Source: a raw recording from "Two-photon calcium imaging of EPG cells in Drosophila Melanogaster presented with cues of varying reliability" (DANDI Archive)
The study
The authors image EPG head-direction neurons in head-fixed Drosophila walking on an air-supported ball, with visual and/or wind cues of varying reliability, to ask how cue reliability shapes the heading signal and how cues are combined and learned.

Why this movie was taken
One of several flies recorded with a bright stripe in closed loop while gain changes. Adult female (fly 17, 60D05/GCaMP7f); GCaMP7f brightens with calcium. The protocerebral bridge runs across the frame; each half maps the full circle of directions. Top: fluorescence, mean of 12 planes. Bottom: rise above each pixel's 20th percentile in this clip; leftover brain movement also shows there. Normal gain until 19.8 s, then inverted gain (stripe moves the wrong way when the fly turns) to 59.46 s. Cumulative heading on the ball: 0 to -363° by 4.5 s, -358° to -432° until 24 s, -440° at 28.5 s, -519° at 33 s, -696° at 36 s, -821° at 46.5 s, -760° at 48 s, then -769° to -782°. 183 frames, about 0.33 s apart, each averaging 3 volumes. Excerpt of a longer recording; rigid in-plane motion correction, smoothed, rotated 90°, possibly mirrored; no scale. The stripe and fly are not shown.

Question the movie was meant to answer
How does the position and strength of EPG activity along the bridge relate to the fly's turning before and after the gain switch?

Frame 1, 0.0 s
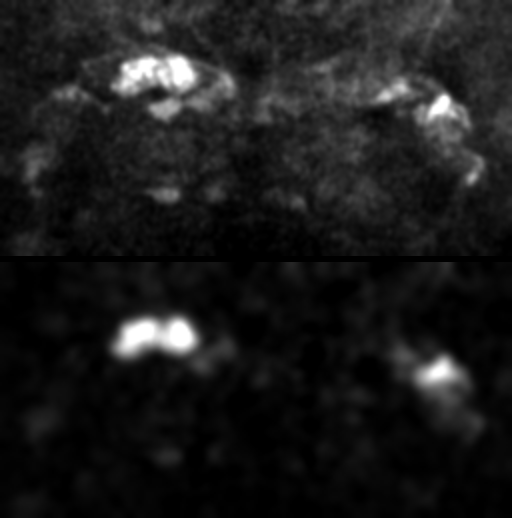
EPG neurons make up the fly's compass. From work in other flies, each has dendrites in one wedge of the ellipsoid body ring and sends an axon to a glomerulus in the protocerebral bridge. Recurrent excitation, with broad inhibition partly from Delta7 neurons in the bridge, confines activity to one bump. PEN neurons push the bump around the ring when the fly turns, while visual ring neurons anchor it through plastic inhibitory synapses. Because each half of the bridge carries a full copy of the ring, one heading should appear as two bumps, one per half.

That is the state here: GCaMP7f reports high calcium in two adjoining patches midway along one half, and in a weaker patch toward the outer part of the other, while glomeruli between them stay near baseline. Both patches persist in the rise-above-baseline view, so they reflect activity rather than expression alone. The unequal strength may come from labelling, depth or real asymmetry; one frame cannot say.

Stripe and self-motion now agree. At 19.8 s, inverted gain will set them in conflict, testing which cue moves the bump and whether its strength suffers. A single frame shows a heading estimate, but not which direction it represents.

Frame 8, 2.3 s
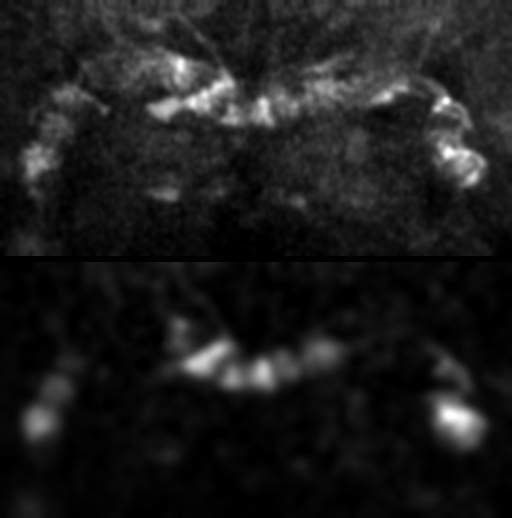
The compass bump is travelling around its ring, slowly at first and then fast. Until 2.0 s, EPG calcium creeps from glomerulus to glomerulus: toward the midline in one half and toward the outer end in the other, the same way across the bridge, as expected of two copies of one map. Between 2.0 and 2.3 s, activity breaks out on both sides of the midline and at both outer ends. This is probably the bump wrapping around, since the inner and outer ends of each half are neighbours on the ring.

The fly turns through 363° by 4.5 s, so PEN drive and the moving stripe could both be pushing the bump; with cues agreeing, they cannot be separated. The weaker, broader signal at 2.3 s may be a fast bump smeared by averaging and GCaMP7f decay, not a less certain compass. The outer end of the previously weaker half is now strongest, so the earlier imbalance is not a fixed difference between halves.

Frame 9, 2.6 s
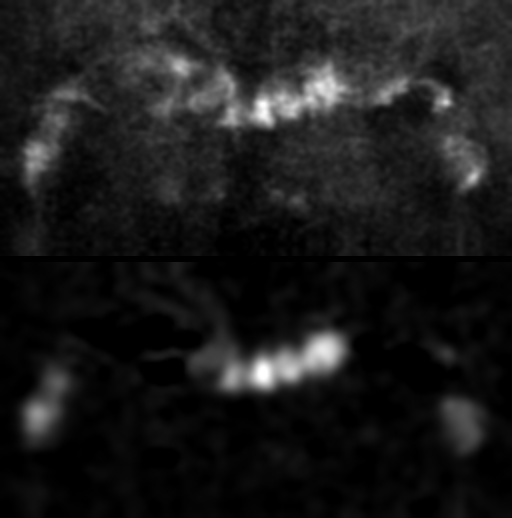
The compass bump wraps around the ends of its map and carries on in the same direction. In the half where EPG activity was running toward the outer end, calcium there falls while the glomeruli nearest the midline brighten, with the rise reaching a third one outward. In the other half, the inner glomeruli fade and the outer-end pair stays active, its inner member gaining slightly. Both copies therefore leave one end of the map and re-enter at the other, which strengthens the wraparound reading over a random scatter of activity. The brain slips out of focus for this one frame, so the steepness of the losses is partly optical, but the brightening sites cannot be explained that way.

As the fly is still within its large turn, asymmetric PEN input is probably exciting EPG neurons ahead of the bump while broad inhibition silences those behind. The lingering glow in the glomeruli being left is probably partly slow GCaMP7f decay, so the true bump may be narrower. The strong inner peak argues against lasting weakening, but the two copies remain unequal.

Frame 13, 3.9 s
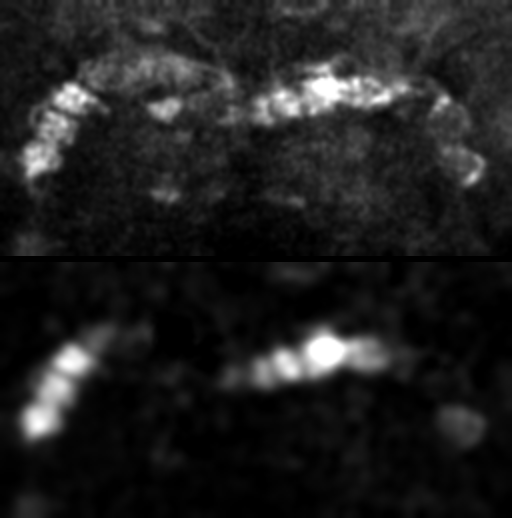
The compass bump keeps moving the same way round its ring, now as two growing, more evenly matched copies. Until 3.3 s it advances slowly. By 3.9 s EPG calcium has recruited the third glomerulus from the outer end in one half, with a faint fourth beyond it. In the other half, activity peaks at the third glomerulus from the midline and spills into the next one outward, while the innermost glomeruli on both sides of the midline fade.

The far outer end of that second half stays active until about 3.3 s, then dims as the bump moves on. That fits broad bump flanks spanning neighbouring ring ends, so its glow was probably not just GCaMP7f decay, as suggested at 2.6 s.

PEN drive and the stripe probably still push together. The stronger peaks may reflect greater PEN or visual drive during turning, or calcium accumulating in slowly passed glomeruli; some of the earliest brightening could be the brain settling back into focus.

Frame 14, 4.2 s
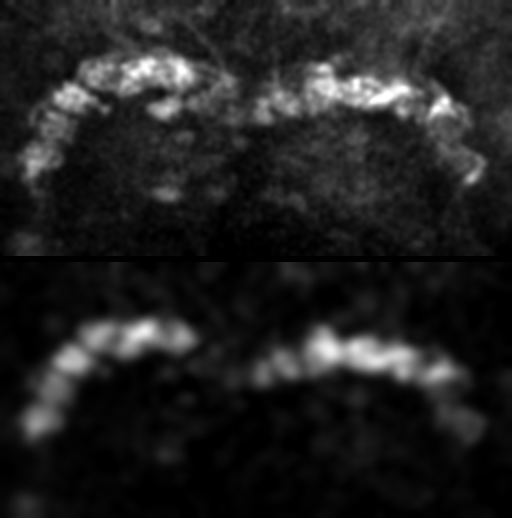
The compass bump surges forward, still in the same direction but far faster than its creep up to 3.3 s. In the half where EPG activity had filled the three outermost glomeruli, calcium jumps into the next three toward the midline, and the brightest site shifts about two glomeruli. In the other half, the former peak and inner glomeruli dim as those farther outward brighten, nearly to the end.

Asymmetric PEN input during a fast turn probably drives this, with the stripe pulling the same way. The fading tail in glomeruli just left is probably GCaMP7f decay plus averaging across three volumes; lower peaks spread over more glomeruli fit a smeared bump better than a weakened one, though true broadening is possible.

The leading activity is nearing where the bump began, midway in one half and toward the outer end of the other. One lap for a 363° turn completed by 4.5 s would mean roughly faithful tracking.

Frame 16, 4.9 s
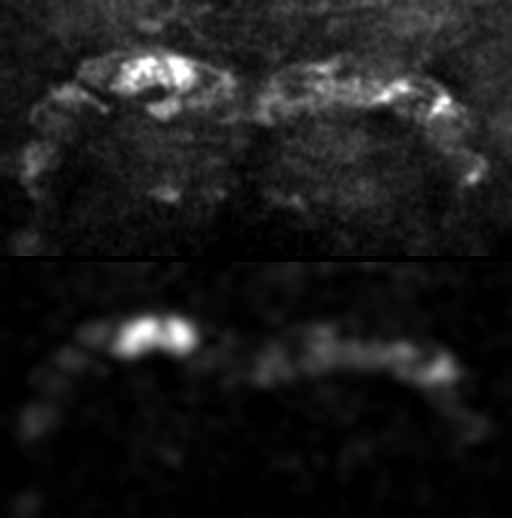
The compass bump comes to rest as the fly's turn ends, and it narrows as it stops. In the half where EPG activity had stretched from the outer end to the middle, the trailing glomeruli fade step by step over 0.7 s, while two adjoining midway glomeruli brighten strongly, the one nearer the midline catching up. In the other half the inner glomeruli dim, leaving a weak peak toward the outer end. This supports reading the spread at 4.2 s as motion smear plus GCaMP7f decay. With turning-related PEN drive probably balanced again, recurrent excitation and broad inhibition would hold activity in one place.

The bump is back roughly where it began, after one apparent lap for a turn of about 363°, so tracking is close to one-to-one. The initial imbalance has returned with it, which suggests unequal labelling or depth at these particular glomeruli, though brain movement may also dull the weaker half.

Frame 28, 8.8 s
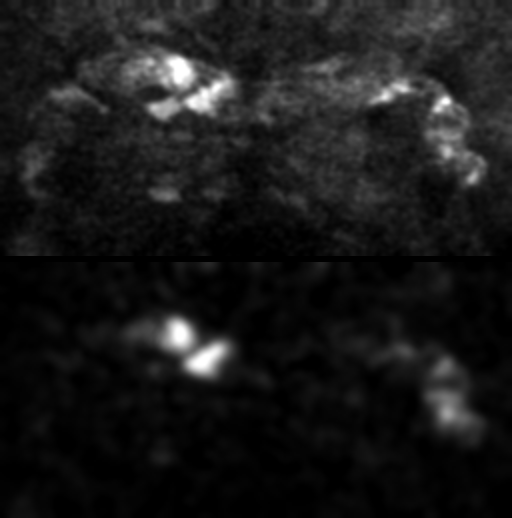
The compass bump holds almost still for about 3 s, then steps quickly in the direction it travelled during the lap. From 4.9 to 8.2 s EPG calcium stays in the same midway pair, as expected of recurrent excitation and inhibition storing a heading, probably with the stripe anchoring it. The fly's heading changes by only a few degrees until 7.5 s, so there is little for PEN neurons to integrate.

Between 8.2 and 8.8 s, the outer member of that pair fades, the inner one strengthens and the next glomerulus toward the midline lights up. The other half's copy moves into its outermost glomeruli. The shift is about 70°, between one and two glomeruli, and the fly turns 61° in the negative direction between 7.5 and 9.0 s. A turn renewing PEN drive, with the stripe agreeing, therefore explains both its direction and its size.

Both copies dim around 6.9–7.5 s, the weaker one nearly vanishing, and then recover. Steady landmarks in the bridge dim at the same time, so a focus shift explains at least part of this. The first half's peak does not move, so the stored position survives.

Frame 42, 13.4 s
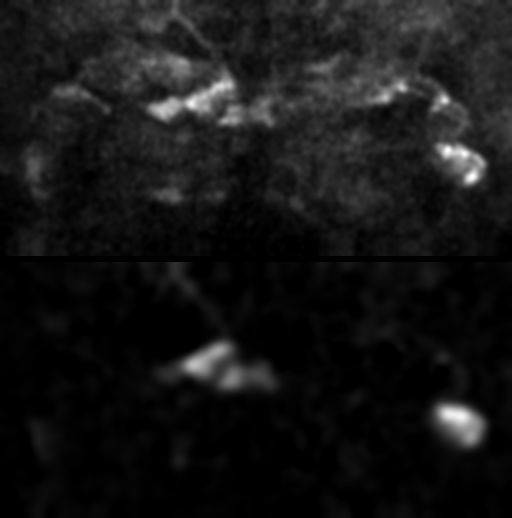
The compass bump reverses, then swings forward again past its earlier position, showing that it can be driven either way round the ring. At 9.5 s EPG calcium favours the inner glomerulus of the pair; by 10.5–11.1 s it has backed up by one to two glomeruli, and the other half's copy shifts correspondingly inward. From 11.8 s both copies advance, reaching the innermost glomeruli in one half and the outer tip of the other by 12.7 s, then largely hold. The 8.8 s step was therefore only a brief stop.

PEN drive probably switches sides with the fly's turns, as the stripe agrees: heading goes +54° between 9.0 and 10.5 s while the bump backs up about 60°, then −67° by 13.5 s while the bump advances about 95°. The match in direction is exact and in size approximate.

Activity just across the midline fits the outer-tip copy's flank wrapping around. That tip now outshines its partner, supporting glomerulus-specific labelling or depth. A thin process entering the bridge also brightens, perhaps the cell-body fibre of an active EPG neuron.

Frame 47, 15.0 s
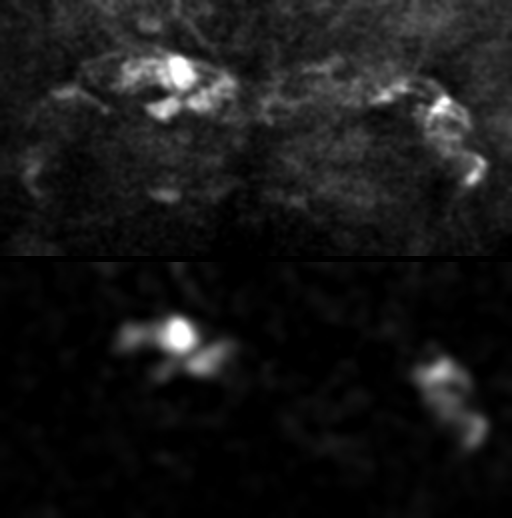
The compass bump holds until about 14.0 s, then swings back the way it came, so this heading is stored only briefly. At 14.4 s EPG calcium begins to leave the glomeruli beside the midline and appears in the next one outward; by 14.7 s that site dominates, and by 15.0 s activity reaches its outer neighbour. The other copy leaves the outer tip for glomeruli closer to the midline, so both copies shift the same way around the ring.

The fly turns 61° in the positive direction between 13.5 and 15.0 s, and the bump moves back by about 60°, so PEN bias and the stripe together still give nearly one-to-one tracking. Positive turns thus carry the bump against its opening-lap direction, negative turns with it. The bump stops within about one glomerulus of its 4.9–8.2 s resting place, and strong calcium there again favours glomerulus-specific labelling or depth over a stronger heading signal. Lingering calcium in the glomeruli being left is probably partly GCaMP7f decay.

The patch across the midline fades as the outer-tip copy retreats, supporting its reading as a wrapped flank.

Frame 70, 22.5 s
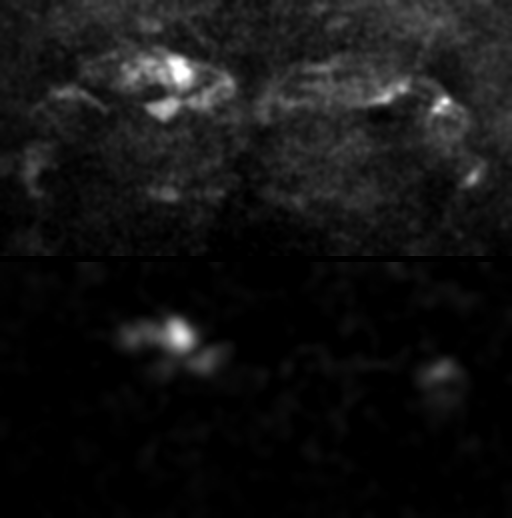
The compass bump now holds one position for over 7 s, straight through the switch to inverted gain at 19.8 s. EPG calcium keeps peaking in the same midway glomerulus, and only the balance of its neighbours wavers: outward at 16.3 s, toward the midline from 17.6 to 21.2 s, partly back by 22.5 s. The other copy wavers in the matching direction. The first of these changes accompanies a slow negative turn of 41° between 16.5 and 19.5 s, which moves the bump by about half a glomerulus.

The absence of a jump at the switch is expected, because inverted gain creates conflict only when the fly turns, and heading stays within 3° from 19.5 to 22.5 s. Stability here therefore does not show that self-motion has beaten the stripe.

Both copies weaken by 22.5 s, and the outer tip has gone quiet. Because the second copy had already dimmed at 18.9 s and partly recovered at 19.9 s, the gain switch is not a clear cause. Less walking-related drive could lower EPG activity while recurrent excitation preserves its position. Focus stays steady, so an optical cause is unlikely.

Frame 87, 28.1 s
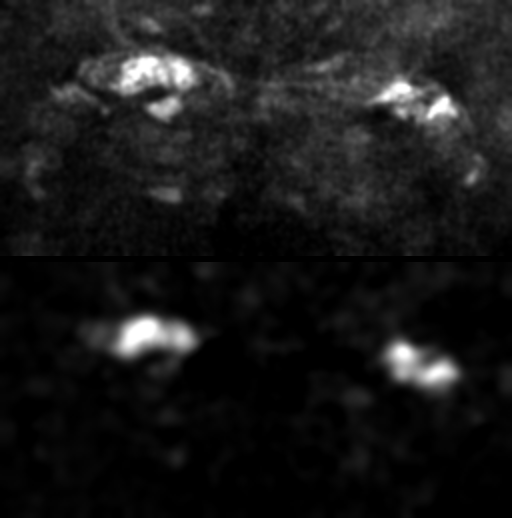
The compass bump strengthens and shifts by about one glomerulus between 24.5 and 25.5 s, then holds. EPG calcium is weak until then, lowest near 23.8 s when the second copy nearly vanishes. It then jumps in both halves, moving outward in one and toward the midline in the other, so both copies travel the same way around the ring. From about 25.8 s the peaks stay put, while the second copy's inner member brightens further.

This is opposite to the bump's travel in the opening lap of negative turning, yet the fly turns negatively here too, by 39° between 24.0 and 25.5 s, and the bump stops when the turn stops. That is what the inverted stripe should cause if ring neurons override PEN drive: turn and bump are still coupled, with the sign reversed. One small turn after a weak spell leaves drift possible, but a counter-turn does not show in the heading record.

The stronger peaks argue against conflict simply weakening the bump. Renewed walking drive probably contributes; dimming near the midline fits broad inhibition.

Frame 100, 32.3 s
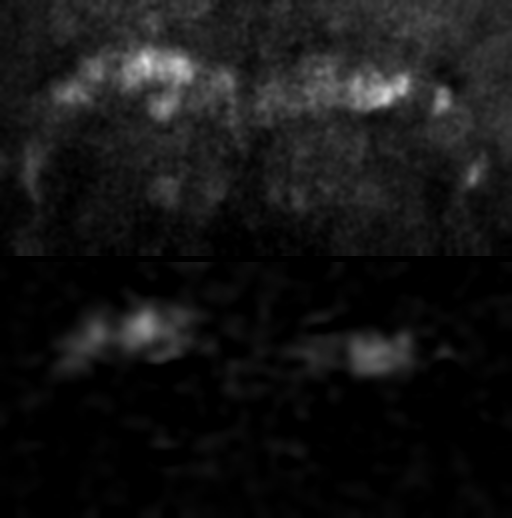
The compass bump sits still until about 29.4 s, then creeps the same way as its step at 24.5–25.5 s. EPG calcium spreads toward the midline in the second half from 30.1 s, recruiting another glomerulus by 31.0 s as the outer member fades. In the first half it extends outward, though the midway peak stays brightest, so the centre has moved about one glomerulus.

The fly turns 79° in the negative direction between 28.5 and 33 s, yet the bump travels opposite to its path in the opening negative lap. PEN drive alone should have repeated that path, so this strengthens the 28.1 s suggestion that the inverted stripe, through ring-neuron inhibition, is overriding self-motion.

Conflict or smearing could broaden the bump, and activity does span more glomeruli by 31.7 s. The abrupt dimming at 32.3 s is weaker evidence: the whole bridge blurs, so brain movement probably contributes and a true loss of strength cannot be inferred.

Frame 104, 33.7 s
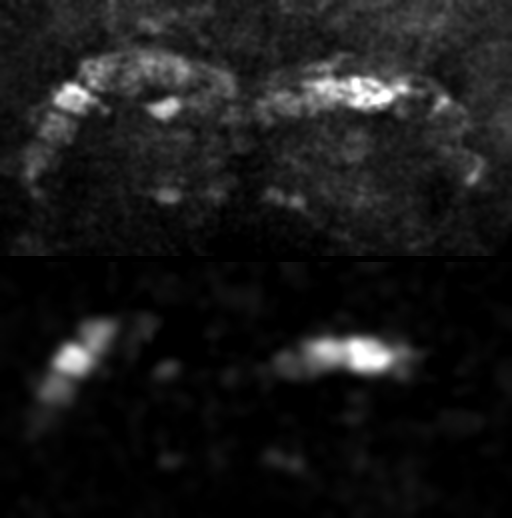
The compass bump holds its place until about 33.3 s, then steps abruptly and strongly against its opening-lap direction. In the first half, EPG calcium leaves the midway glomeruli and concentrates farther outward within a third of a second. In the second half the old peak persists while its neighbour toward the midline brightens, so both copies shift the same way round the ring, by roughly one glomerulus.

The fly turns 177° in the negative direction between 33 and 36 s, 130° of it by 34.5 s, so this step falls within the fast part of that turn. PEN drive alone should have pushed the bump the other way. The inverted stripe, acting through ring neurons, is therefore the likelier driver, and a brief counter-turn would have to hide inside a fast turn.

The second half's peak ends brighter than at 29–32 s and the first half's about as bright, so cue conflict is not simply weakening the bump. Sharp glomeruli return by 32.7 s, supporting brain movement as the main cause of the 32.3 s dimming.

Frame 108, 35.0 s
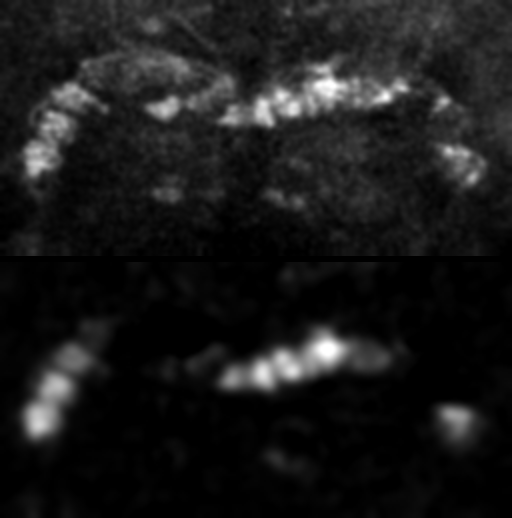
The compass bump surges on against its opening-lap direction, so the 33.3 s step was the start of one continuous sweep. In the first half, the one brighter at 0.0 s, EPG calcium runs from the third glomerulus from the outer end at 34.3 s to the outermost by 35.0 s. In the second half it runs from midway toward the midline, and the innermost glomeruli switch on. The second half's outer tip and the first half's innermost glomeruli begin to glow, as expected where ring ends meet. The bump covers roughly 75° between 33.7 and 35.0 s.

The fly makes its fastest turn since the opening lap here, in the same negative direction, so PEN drive alone should repeat the opening path. The bump runs that path backwards, as the inverted stripe predicts. Ring neurons carrying the stripe are probably winning even when turning drives PEN neurons hard, which strengthens the 28.1–33.7 s case considerably.

Peaks are as strong as in the opening lap's fast phase, so direct conflict does not suppress the bump. The broad activity probably combines rapid motion with GCaMP7f decay, so it need not mean an uncertain compass.

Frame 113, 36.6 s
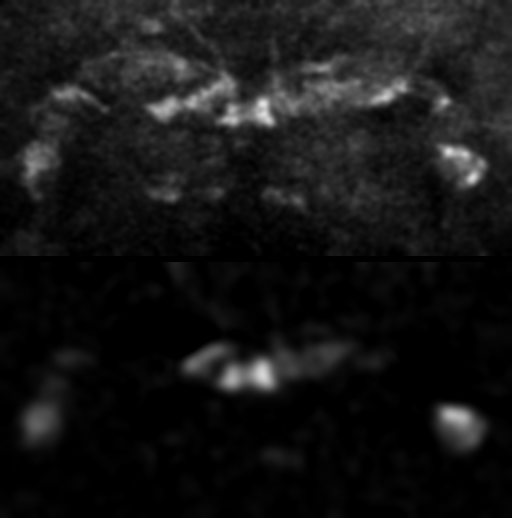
The compass bump crosses the ends of its map, still travelling against its opening-lap direction, and slows as the fly's turn ends. In the first half, EPG activity drains from the outermost glomeruli while the two nearest the midline brighten. In the second half the innermost glomerulus stays active, those behind it fade over about 1.3 s, and the outer tip holds its new glow. Both copies leave one end of the map and re-enter at the other, the reverse of the 2.3 s crossing.

Since 33.0 s both copies have moved roughly 160°, close to the 177° turn between 33 and 36 s. A half-turn ends at nearly the same place either way, so the path matters: the first half's activity passed from midway to the outer end, not to the midline. That is the route the inverted stripe predicts and PEN drive opposes. The stripe therefore probably sets both the direction and the size of the movement.

The gradual loss behind the bump probably combines GCaMP7f decay with broad inhibition. The lower peaks fit weaker drive as turning slows, from about 87° to 31° per second between successive 1.5 s intervals.

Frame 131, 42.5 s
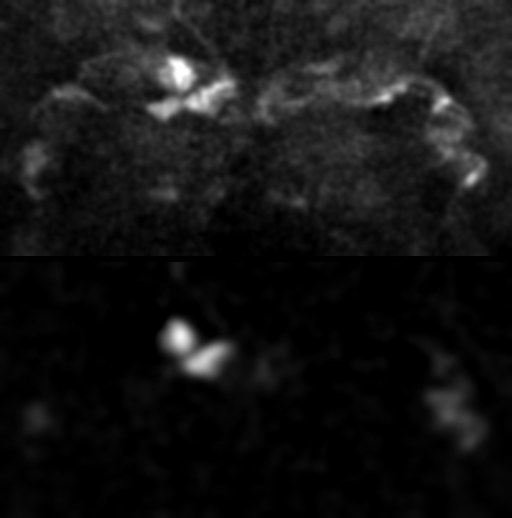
The compass bump mostly holds beside the ends of its map for about 4 s, then steps on against its opening-lap direction. By 37.6 s the glow left along the second half has gone, supporting GCaMP7f decay as part of the earlier smear. Until 40.5 s EPG calcium stays in the glomeruli beside the midline and the second half's outer tip; near 40.2 s the balance swings back by less than half a glomerulus. Heading changes by only 19° from 36.0 to 40.5 s, so a held position is what either cue predicts.

Between 40.5 and 42.5 s, the glomeruli at the midline fade and the third one outward in the first half lights up strongly. The second half's copy spreads from its outer tip toward the midline, so both shift together by about 60°, between one and two glomeruli.

The fly turns 22° in the negative direction between 40.5 and 42.0 s and 44° more by 43.5 s. In the opening lap such turning moved the bump the other way, so this step again follows the inverted stripe rather than PEN drive. The strong, compact peak argues against conflict steadily weakening the bump; the fainter second copy probably reflects labelling or depth.

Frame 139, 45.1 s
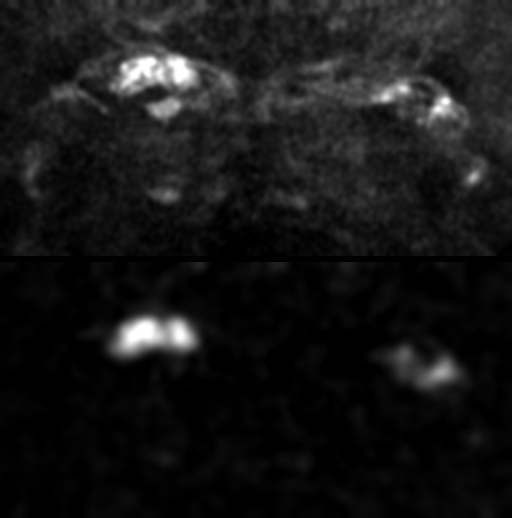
The compass bump moves on against its opening-lap direction, with a quick step and then a slower shift, and it strengthens as it goes. Until 43.5 s EPG calcium holds at the third glomerulus from the midline in the first half while its inner neighbour fades. Between 43.5 and 44.1 s the next glomerulus outward switches on, and by 45.1 s it slightly outshines the third. The second half's copy leaves its outer end in step and begins recruiting a glomerulus nearer the midline.

The bump has now moved about 140° since 36.6 s, against a 120° negative turn between 36 and 45 s. PEN drive predicts the opposite direction; the inverted stripe predicts this one, at about this size. Counted from 24 s, the fly has turned about 405° and the bump has run about 400° backwards, more than a full lap, so the compass is tightly coupled to turning but with its sign reversed. Vision, through ring neurons, therefore probably dominates self-motion throughout this stretch.

Both copies brighten, so prolonged conflict has not simply weakened the bump; turning or walking drive may contribute.

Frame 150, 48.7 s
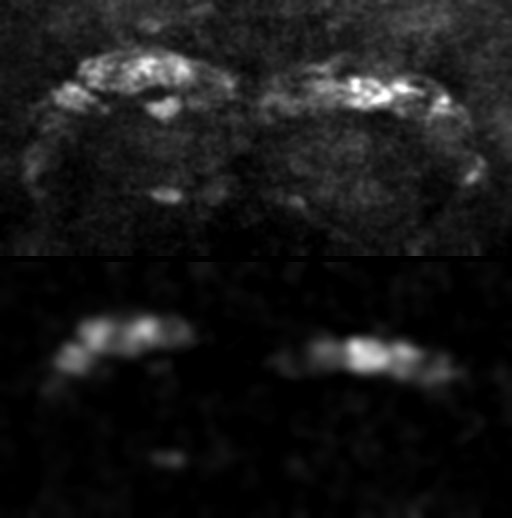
The compass bump widens and creeps further against its opening-lap direction as the fly turns back. Both copies stay nearly in place until about 46.4 s; a one-frame dimming at 46.7 s is mostly brain movement. EPG calcium then spreads outward in the first half and toward the midline in the second. At 47.7–48.0 s it also appears on the opposite flank, in glomeruli nearer the midline in the first half and farther out in the second. That flank is nearly gone by 48.7 s, leaving a net shift of about one glomerulus.

The fly turns 61° in the positive direction between 46.5 and 48 s. Before the switch, such a turn moved the bump against its opening-lap direction (15.0 s), so PEN drive predicts the net shift, and the inverted stripe predicts the opposite. The transient flank lies where the stripe should push. The bump may therefore be pulled both ways, with self-motion winning this time, unlike 24–45 s. Drift or a late response to the earlier negative turn remains possible.

Both copies now span three to four glomeruli. Opposing PEN and visual inputs could widen the bump, but GCaMP7f decay and motion smear could too.

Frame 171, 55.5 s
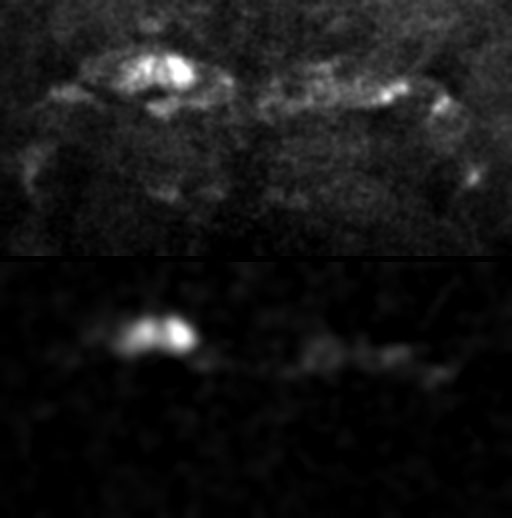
The compass bump weakens and spreads while the fly stops turning, then strengthens abruptly at an earlier position. From 48.7 to 51.0 s EPG calcium fades in place. By 53.3 s it lies in a low, broad band from the outer tip to midway in the first half and from the midline outward in the second, its centre drifting about 60° against the opening-lap direction. Between 54.9 and 55.5 s two midway glomeruli in the first half flare, a jump back of roughly two glomeruli. The flare begins in a sharp frame, but the brain then slips slightly out of focus, so the loss of both flanks and of the second copy at 55.5 s is at least partly optical.

Heading is constant from 49.5 to 54 s and changes 7° by 55.5 s, so neither PEN integration nor the inverted stripe's small motion predicts these shifts. Low walking drive probably lets the bump spread and drift; renewed drive may then let recurrent excitation and Delta7 inhibition sharpen it, perhaps where the stripe input favours. Active conflict is an unlikely cause without turning.

Such shifts without turning weaken the 48.7 s case for self-motion, since drift alone could move the bump that far.

